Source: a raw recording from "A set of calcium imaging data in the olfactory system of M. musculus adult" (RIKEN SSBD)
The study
In vivo two-photon GCaMP imaging of the adult mouse olfactory system (sensory neurons, their axon terminals in glomeruli, and mitral/tufted cells), comparing activity during nasal airflow and during odors at several dilutions.

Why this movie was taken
It is one trial of a concentration series that also has other octylamine dilutions, 'Pna' (probably phenethylamine) trials and a blank. Tracheotomized mouse, olfactory bulb, GCaMP3 in mitral/tufted cells (dendrites in glomeruli, inferred). Odor: octylamine 1:2700 (inferred from the file label). Artificial sniffing, one cycle per 0.6 s (inferred). Stimulus times are not recorded; onset at about 55 s is inferred from sampled trials of the series, and the end is unknown. Both panels show the same 509 x 24 µm strip (0.66 µm per pixel, enlarged 3x). Top: fluorescence, gray, fixed contrast. Bottom: dF/F against the mean of 48-53 s, blurred by 4 µm: black no change, red +30%, yellow +80%, white +150% or more, blue -25%, cyan -50%. Frames are 0.106 s apart, each the mean of 3 scans; excerpt 48.0-69.8 s of a 73 s recording. Single plane; no motion or bleaching correction; detector offset not subtracted. No structures are labelled.

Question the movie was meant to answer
Does fluorescence in the strip change during the trial with this octylamine dilution, and if so where, when, and in what relation to the sniff cycle?

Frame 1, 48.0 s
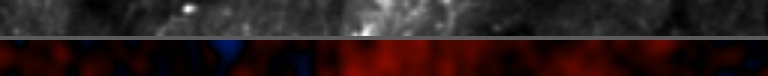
Mitral and tufted cells, the output neurons of the olfactory bulb, are probably being filmed here through their GCaMP3-filled dendrites. Each typically sends one apical dendrite into a single glomerulus, where its tuft receives glutamate from sensory axons that all express the same odorant receptor (PMC2727791), while local interneurons inhibit and shape the response. Calcium entering active dendrites brightens GCaMP3, which lags and smooths the spiking. With the trachea opened, breathing no longer drives nasal flow, and artificial sniffs pull air through the nose about every 0.6 s. In other work, airflow alone activates sensory axons in roughly half of glomeruli, in keeping with receptor-dependent mechanosensitivity (reviewed in PMC13116878), so octylamine should act on an already moving baseline.

At this moment, about 7 s before the inferred odor onset, the bulb is in its airflow-only state. A bright, finely textured patch roughly 80 µm across, the size of a glomerulus, is probably dense dendritic tuft; the dimmer, mottled neuropil on either side may include other glomeruli. Calcium in the bright patch is about 10% above its own pre-odor mean, with weaker elevation in parts of the neighbouring neuropil. That could be the active phase of a sniff or spontaneous activity, and one frame cannot separate them; it is not an odor response.

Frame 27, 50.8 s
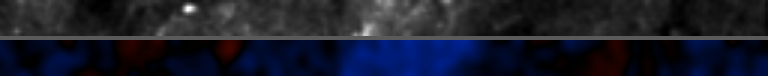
The tufts in the bright, presumed glomerulus are being driven up and down together before any odor is expected, most simply by the artificial sniffs. Their calcium falls to about 10% below the pre-odor mean at 48.4 and 49.0 s, returns to 8-9% above it at 49.8 and 50.4 s, and is about 11% below it again now.

Peaks recur every 0.6 s across the whole interval, matching the inferred sniff period and favouring airflow over random spontaneous activity, although without a recorded sniff signal the link remains indirect. Probably each airflow pulse excites mechanosensitive axons, and calcium is cleared between pulses; inhibition may help shape the falls.

The swing fills the patch up to its edges, as expected of dendrites sharing one glomerular input, while neighbouring neuropil changes by half as much or less and not always in step. The tissue stays in place through the swings, so movement does not explain them.

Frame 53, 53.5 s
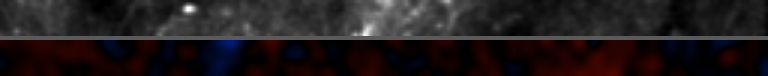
The tufts in the bright, presumed glomerulus are still following airflow, with no sign yet of an odor response. Their calcium completes four more cycles and begins a fifth, peaking 8-11% above the mean at 51.0, 51.6, 52.2 and 52.8 s, falling 9-12% below it between pulses, and standing just past another crest now. The 0.6 s spacing does not drift, as expected of a mechanically paced sniff. Rise and fall take similar times, so brief synaptic loading and slower clearance cannot be told apart at this sampling.

The neuropil at the far end, beyond the small very bright spot, peaks about 0.1 s later and only about half as high: it is raised at 51.1, 51.7 and 53.5 s but low at 52.1 s, when the bright tufts are already rising. The same delay appears before odor in the blank and in the other odor trials checked, so it is a property of this circuit rather than noise. It may belong to another glomerulus with different receptor input or inhibition.

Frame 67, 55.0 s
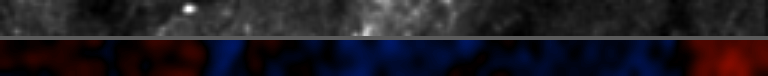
A new activation has appeared that the sniff rhythm does not explain: the neuropil beyond the dark gap, at the end of the strip away from the very bright spot, is now about 10-15% above its pre-odor mean, having been near baseline through 54.9 s. The rise is small, but this territory had varied by no more than about 5% until now, and the bright tufts are below their mean at this moment. It fills the territory and stops at the gap, as expected of mitral and tufted dendrites sharing one glomerular input. It coincides with the inferred odor onset, so octylamine may be reaching receptors that feed this presumed glomerulus. One frame cannot exclude spontaneous activity; persistence or recurrence over coming sniffs would help.

The bright tufts still appear to follow airflow alone. Their calcium swings from about 13% below the mean at 53.7 s to 8% above at 54.0 s and 12% below at 54.3 s, then completes another cycle to a trough at 54.9 s, and is about 5% low now as the next rise begins.

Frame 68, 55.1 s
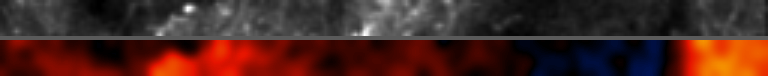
The activation beyond the dark gap is growing into what looks like a genuine octylamine response, and a second territory has joined it. In about 0.1 s, calcium in the gap territory goes from about 11% to nearly 50% above the pre-odor mean, several times the 10% excursions airflow alone produced in the bright tufts. The neuropil beside the very bright spot climbs from near its mean to about 20% overall and 35-45% in its strongest patch. Interpolated between frames, this patch follows by only about 0.03 s, too little to rank the two glomerular inputs by latency.

The bright tufts rise from slightly low to about 10% high, no more than an ordinary sniff swing, and this moment fits the rising phase of the 0.6 s cycle. Probably one airflow pulse is delivering both odor and mechanical drive. The far-end neuropil beyond the very bright spot also reaches about 10%, while the neuropil just before the gap stays near its mean, so the response is selective; that makes whole-tissue movement unlikely. Repetition over later sniffs would strengthen the link to odor.

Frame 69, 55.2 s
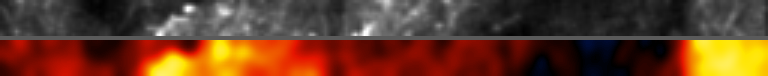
The octylamine response is still building, with strong synaptic drive loading dendritic calcium faster than it is cleared. Beyond the dark gap, calcium climbs to about 85% above the pre-odor mean. The strongest patch beside the very bright spot has caught up at a similar level, while the rest of that territory averages nearer 45-50%. The two presumed inputs therefore load their best-driven dendrites almost together, and the weaker neuropil around the second patch suggests unequal drive more than a late start.

The second response now also reaches toward the bright tufts, where neuropil has risen from about 15% to 35-40%. The active stretch is about 110 µm long and uneven, so it may hold two neighbouring glomeruli, or one large one whose dendrites are recruited unequally. Beyond the very bright spot, far-end neuropil is weakly active at about 17%.

The bright tufts themselves are about 15% raised, slightly above their airflow peaks, and the neuropil before the gap remains near its mean. Such sharp borders suggest receptor-specific input rather than calcium or transmitter spreading through tissue. All of this still fits within one inferred sniff, so sniff-by-sniff repetition is untested.

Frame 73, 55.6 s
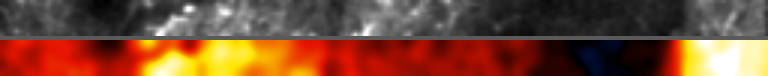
The octylamine response has outlasted one sniff, and a second inferred airflow pulse is adding drive. The two odor territories handle the interval between pulses differently. Beyond the dark gap, calcium climbs from about 85% to 125% above the pre-odor mean by 55.4 s, then rises more slowly to about 135%, with its core at the map's ceiling. It shows no fall between pulses, so firing or transmitter release probably persists, though slow GCaMP3 decay could hide a brief pause.

The territory beside the very bright spot eases by 55.5 s, mainly on its side toward the bright tufts, then rebounds to about 110% in its strongest patches, the first hint of sniff-locked repetition. The far-end neuropil holds a weaker, steadier 20-27%.

The bright tufts dip only to about 10% at 55.4-55.5 s and recover to about 20%, so both trough and peak now lie well above their airflow range. Octylamine need not be the cause: in the blank trial the same tufts also rise to 20-35% just after this time while the gap territory stays silent. A flow change at valve opening, or residual odor, is therefore at least as likely.

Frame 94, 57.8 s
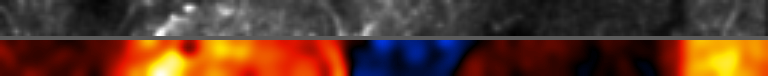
The octylamine response is becoming a sustained but sniff-modulated state, and the glomeruli are parting in how well they hold it. Both odor territories crest at 55.8 s and again about every 0.6 s, at 56.4, 57.0 and 57.6 s. From first to last crest, calcium beyond the dark gap falls from about 137% to 102% above the pre-odor mean, and the wider neuropil beside the very bright spot from 88% to 66%, while its strongest patch keeps about 130%. Receptor adaptation or growing inhibition could explain this uneven decline; fading odor alone would more likely lower all of them.

The bright tufts first ride well above their airflow range, with crests of 28% at 55.8 s and 24% at 56.3 s, then sink, and are now about 8% below their mean in a trough. In the blank they stay lifted through this time, so octylamine is probably recruiting inhibition onto them. Their deficit meets the active territory along a thin curved process, perhaps at a glomerular border, which brightens gradually to about 50% by 56.4-57 s with little sniff ripple.

The neuropil beyond the very bright spot peaks near 30% until about 56.3 s and falls to about 10%: a weaker, briefer response.

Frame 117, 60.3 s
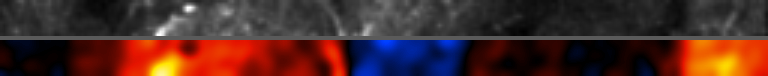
The octylamine response is clearly breathing with the sniff while its overall level fades. Beyond the dark gap, calcium crests at about 98%, 93%, 85% and 84% above the pre-odor mean at 58.2, 58.8, 59.4 and 60.0 s, and its troughs slide from near 60% to about 50% now.

The territory beside the very bright spot crests within about 0.03 s of it and also weakens, mainly on its side toward the bright tufts, leaving a strong focus and the thin curved border process. Receptor adaptation, inhibition or thinning odor could each explain this; in other work, habituation of glomerular responses after a prolonged odor mainly reflects reduced sensory input (PMC4585128).

The bright tufts keep their airflow rhythm but sit lower: crests fall from 9% to about 5% above their mean, and troughs deepen from about 7% to 12% below. They crest about 0.1 s before the odor territories in every one of these cycles. Odor drive may outlast the mechanical pulse, or octylamine may need longer to reach and open the transduction pathway.

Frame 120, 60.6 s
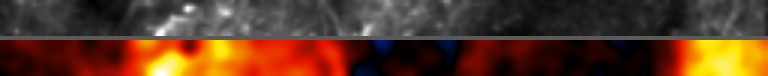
One inferred sniff is re-exciting the bulb, and the airflow-driven tufts answer before the odor territories. The bright tufts go from about 12% below the pre-odor mean to near it by 60.4 s, peak about 5% above it at 60.5 s, and are already slipping. The territory beside the very bright spot starts up by 60.4 s and climbs from about 75% to over 100% in its strongest part. Dendrites beyond the dark gap are still near 46% at 60.4 s, then jump to about 70% and reach 80% now, with their core above 100%.

The tufts' lead is the 0.1 s seen in the preceding cycles. Mechanical drive probably begins with flow itself, whereas octylamine must reach and activate receptors through slower signalling. The gap territory leaves its trough slightly after the other odor territory, by less than one frame, and both crest together, so a different input latency is not established.

This crest is lower than the 93% and 85% at 58.8 and 59.4 s, so the fading now affects peaks as well as troughs.

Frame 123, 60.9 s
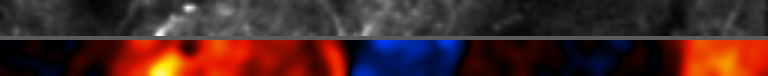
The airflow pulse has passed and the bulb is emptying its calcium load, with the bright tufts relaxing first. They fall from near their pre-odor mean to about 12% below by 60.8 s, then level off. Dendrites beyond the dark gap are still losing calcium, going from about 80% above the mean to 43% now. Octylamine-driven firing probably outlasts the mechanical drive, although a larger GCaMP3 signal also takes longer to clear.

The bright tufts' deficit resembles their deepest pre-odor troughs, so by itself it need not mean odor-evoked inhibition. Their latest peak, however, was only about half its pre-odor height; lateral inhibition, adaptation or bleaching could be lowering it. In the blank the same tufts are still above their mean at this time, which favours an effect of octylamine.

Beside the very bright spot, the strongest part of the focus stays near 95%, while the side toward the bright tufts sinks to about 16% and the thin border process holds about 35%. These dendrites may differ in input or clearance. Beyond the gap, this level is slightly under the previous trough of 46%, so fading over this cycle is small.

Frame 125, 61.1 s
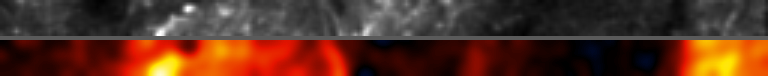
The next airflow pulse is re-exciting the bulb, and the airflow-driven tufts again lead. Their calcium jumps from about 11% below the pre-odor mean to 3% above it by 61.0 s, then barely changes. The rise comes 0.6 s after the last one, as the sniff period predicts. So abrupt a rise suggests synchronous synaptic drive to dendrites sharing one input.

The territory beside the very bright spot starts up by 61.0 s, and its focus now averages about 85%, with more than 110% at its strongest point. Beyond the dark gap, dendrites stay near 42% until 61.0 s and only now reach about 60%, up to 80% in their core. The roughly 0.1 s lag behind the tufts has therefore repeated, making chance or noise less likely; slower odor transduction or early inhibition could cause it.

A narrow band along the bright tufts' far border rises to about 14% with them, higher than the tufts themselves. Its dendrites may belong to a neighbouring glomerulus that escapes whatever is holding the tufts down.

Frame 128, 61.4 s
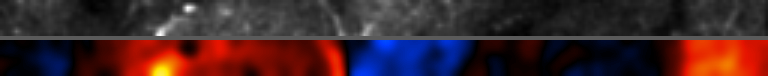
The airflow pulse has passed and the bulb is clearing calcium again, in the same order as one inferred sniff earlier. The bright tufts are already slipping at 61.2 s and reach about 15% below their pre-odor mean now, while dendrites beyond the dark gap hold their peak of about 60% through 61.2 s before dropping to about 38%. A second cycle with this sequence makes longer octylamine drive more likely, though slower GCaMP3 decay from a larger load remains possible.

Beyond the gap, this peak is well below the 80% of the previous sniff, the largest step down between successive peaks since the odor response began. Adaptation, inhibition or thinning odor could cause it; the bright tufts' slightly deeper trough also leaves room for bleaching.

Beside the very bright spot, the focus keeps about 55%, more at its strongest point, while the side toward the bright tufts falls to about 13%, leaving the border process near 30%. Such unequal retention suggests locally different input or clearance.

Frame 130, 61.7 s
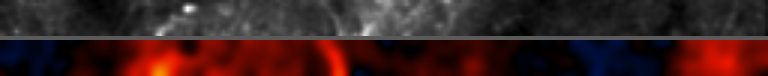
The next airflow pulse is re-exciting the bright tufts while the octylamine-driven dendrites are still clearing calcium. The tufts begin recovering at 61.5 s and now jump to about 4% above their pre-odor mean. This rise, about 0.6 s after the last, keeps the sniff timing. The narrow band along their far border recovers too, to about 10%.

Dendrites beyond the dark gap meanwhile sink from about 38% to 21%, and the focus beside the very bright spot from about 55% to 37%. Such opposite changes argue against a shared focus or illumination shift. At the matching moment one sniff earlier, dendrites beyond the gap had stopped falling and the focus was already rising; now both are still dropping, the first sign that octylamine drive may not be renewed by this pulse.

The level beyond the gap is half the 42% trough of one sniff earlier, so octylamine drive is weakening through adaptation, inhibition or thinning odor. The tufts' return above their mean makes bleaching a poor explanation. The border process holds near 30%, suggesting slower clearance or more sustained input.

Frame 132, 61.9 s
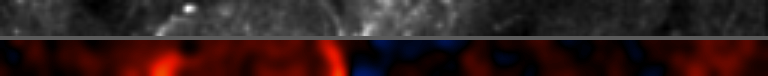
The octylamine drive has failed to return with this sniff, although the airflow drive did. The bright tufts hold about 4% above their pre-odor mean at 61.8 s, then slip to just under it now, on the same timing as their previous pulse. Dendrites beyond the dark gap keep losing calcium instead of rebounding, from about 21% to 9% above their mean, and the focus beside the very bright spot falls from about 37% to 28%. Both decline smoothly, roughly halving every 0.3 s, as expected of calcium and indicator relaxing without new input.

Because the airflow pulse still arrived, odor leaving the nasal stream is the simplest explanation; adaptation or inhibition would have to silence both territories together. In the blank trial the lift of the bright tufts also ends at about this time, which points to a common end of delivery near 61.3 s. The border process stays near 30%, level with the focus, favouring slower clearance or separate input there. The neuropil before the gap stays within a few percent of its mean, too little to read as inhibition or its release.

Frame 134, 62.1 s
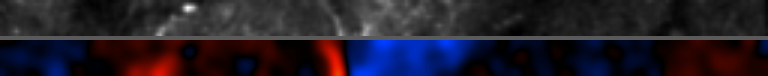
The bulb is entering the trough after the airflow pulse, and no delayed octylamine rebound has come, which strengthens the view that odor drive did not return with this sniff. Calcium in the bright tufts falls together across the patch, from about the pre-odor mean to 10% below at 62.0 s and 16% now. That is about 0.6 s after their last trough and about as deep, so airflow alone probably still paces these dendrites.

The odor territories now simply drain: the focus beside the very bright spot goes from about 28% to 16%, much of the neuropil between it and the border process nears its mean, and dendrites beyond the dark gap keep only about 5%. The neuropil beyond the very bright spot slips about 4% below its mean, within its ordinary sniff swing.

The border process stays near 30%, now clearly above the former focus. It has not shifted in place since it brightened, so displacement is unlikely; it may clear calcium slowly or receive separate input.

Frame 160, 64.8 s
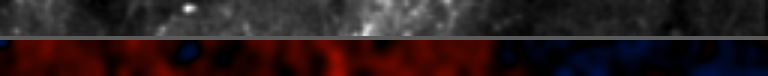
The bulb has returned to an airflow-driven state, with no octylamine rebound across more than four inferred sniffs. The bright tufts recover at once: from 16% below their pre-odor mean at 62.1 s they reach 7% above it at 62.3 s, then 8-9% at 62.9, 63.6, 64.2 s and now, close to pre-odor peaks and nearly twice the 4-5% of the late odor sniffs. Recovery within one or two sniffs of odor loss weakens bleaching as the reason those peaks sank and makes reversible suppression, perhaps lateral inhibition, more plausible.

Dendrites beyond the dark gap settle 2-5% below their mean, too little to call inhibition. Beside the very bright spot, only about 7% remains. The border process drains slowly, from about 30% at 62.1-62.9 s to 16%, long after its neighbours emptied.

The neuropil beyond the very bright spot again follows the tufts by about 0.1 s: it is still below its mean at 63.4 s while they are already rising, and high at 63.8 s as they fall. The pre-odor delay is therefore intact, probably reflecting different input or inhibition.

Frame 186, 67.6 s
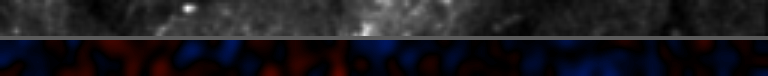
The bulb stays in its airflow-only rhythm, and the bright tufts have regained their full drive. Their calcium peaks 11-14% above the pre-odor mean at 65.4, 66.0, 66.6 and 67.1 s, falls 7-10% below it between pulses, and is near the mean now. Those peaks keep the 0.6 s timing. They equal or slightly exceed pre-odor peaks, so bleaching cannot explain the low peaks during odor; reversible suppression, such as lateral inhibition, fits better. A few percent of the height comes from a slow upward drift of the whole trace rather than larger swings.

The neuropil beyond the very bright spot runs about 0.1 s later than the tufts: it is low at 65.2 s while they are raised, and still 4-8% up at 66.1-66.2 s as they fall below their mean. The repeated offset suggests a later, separate input or local inhibition.

Octylamine activation has not returned. The dendrites beyond the gap stay within 5% of their mean, and the border process has drained below 10%, completing a decay of several seconds.

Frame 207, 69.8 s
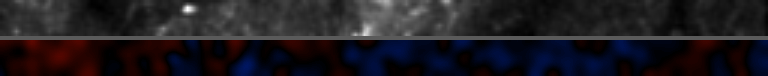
The bulb ends the excerpt paced by airflow alone, with no return of octylamine drive. The bright tufts peak about 13% above their pre-odor mean at 67.8 s, 16% at 68.3 and 68.9 s and 13% at 69.6 s, fall 5-8% below it between pulses, and are slightly low now. These moments still fit the 0.6 s sniff. The peaks are a little higher and the troughs shallower than before odor, so the swing itself is back to its original size on a slightly raised baseline, consistent with recovery from reversible suppression.

The neuropil beyond the very bright spot follows about 0.1 s later in each cycle. It is only weakly raised when the tufts peak at 68.3 s, slightly low at 69.4 s when they are near their mean, and about 5% up now as they fall. The delay was present before odor and after it, so separate, slower input or delaying inhibition is more credible than noise.

Dendrites beyond the gap stay within a few percent of their mean. Octylamine therefore probably recruited selected glomeruli transiently, leaving the airflow rhythm intact.

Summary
Mitral and tufted cells probably carry GCaMP3 here, their dendrites gathering receptor-specific input within glomeruli. Before odor (48-54.9 s), the bright, presumed glomerular tufts swing about 10% either side of their mean every 0.6 s, fitting airflow pulses.

From 55.0 s, dendrites beyond the dark gap activate, joined within about 0.1 s by neuropil between the very bright spot and the bright tufts. Both build across the first sniff and crest at 55.8 s, at about 137% beyond the gap (its core at the map's ceiling) and in the second territory's strongest patch. The response then ripples with each sniff and weakens unevenly. The bright tufts rise to 24-28% at first, then sink until their crests reach only about 5%.

The last odor-territory rebound is at 61.1 s; at 61.7-61.9 s the tufts rebound but the odor territories do not, so delivery has probably ended. Those territories drain by about 62.5 s, except for a thin border process that lingers until about 67 s. Airflow rhythm continues to the end, with the tufts back at pre-odor strength.

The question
Yes, fluorescence changes. Two territories rise strongly from 55.0-55.1 s and ride up and down with about ten successive 0.6 s cycles until 61.1 s, cresting about 0.1 s after the airflow-driven tufts. The neuropil beyond the very bright spot responds more weakly, near 30%, and briefly. The blank trial supports octylamine as the cause: there the gap territory stays within about 5%, and the strong focus beside the very bright spot reaches only about 20%. The blank is not silent, however. Its bright tufts rise to 20-35% from about 55.4 to 61 s, so the tufts' early lift here may come from valve-linked airflow or residual odor. Sniff and valve times were not recorded, so phase is relative to the tufts. Octylamine at 1:100 drives the gap territory similarly, but the second territory more weakly and briefly, so the response is not simply graded. Each dilution checked is a single trial, and the unsubtracted offset makes percentages approximate.

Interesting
First, the bright tufts average near or below their mean at 57-61.4 s, with slightly smaller swings, then recover within one or two sniffs of odor loss. In the blank they stay 10-17% raised over the same time. This could be reversible lateral inhibition by octylamine, or a different airflow or residual-odor lift between trials. Confidence is moderate; bleaching fits poorly. Repeated blanks, local inhibition block and imaging of the sensory terminals would test it.

Second, glomeruli occupy different places in the sniff. The odor territories crest about 0.1 s after the tufts throughout the plateau, and within 0.03 s of each other, while the far-end neuropil lags the tufts by about 0.1 s before odor in all five trials examined. Different receptor input, slower odor transduction or inhibition could set these delays, which matter if timing carries odor information. The far-end lag is fairly secure, its cause unknown. Faster scans with recorded flow would test it.

Third, the curved border process brightens gradually, barely follows the sniff and stays near 30% after neighbouring dendrites have drained. It lights at a fixed place, and outlasts its surroundings in the 1:100 octylamine trial and both Pna trials too, so displacement is unlikely. It may clear calcium slowly or belong to a cell with broader input. Confidence is moderate. Sparse labelling and decay measurements over repeated trials would help.

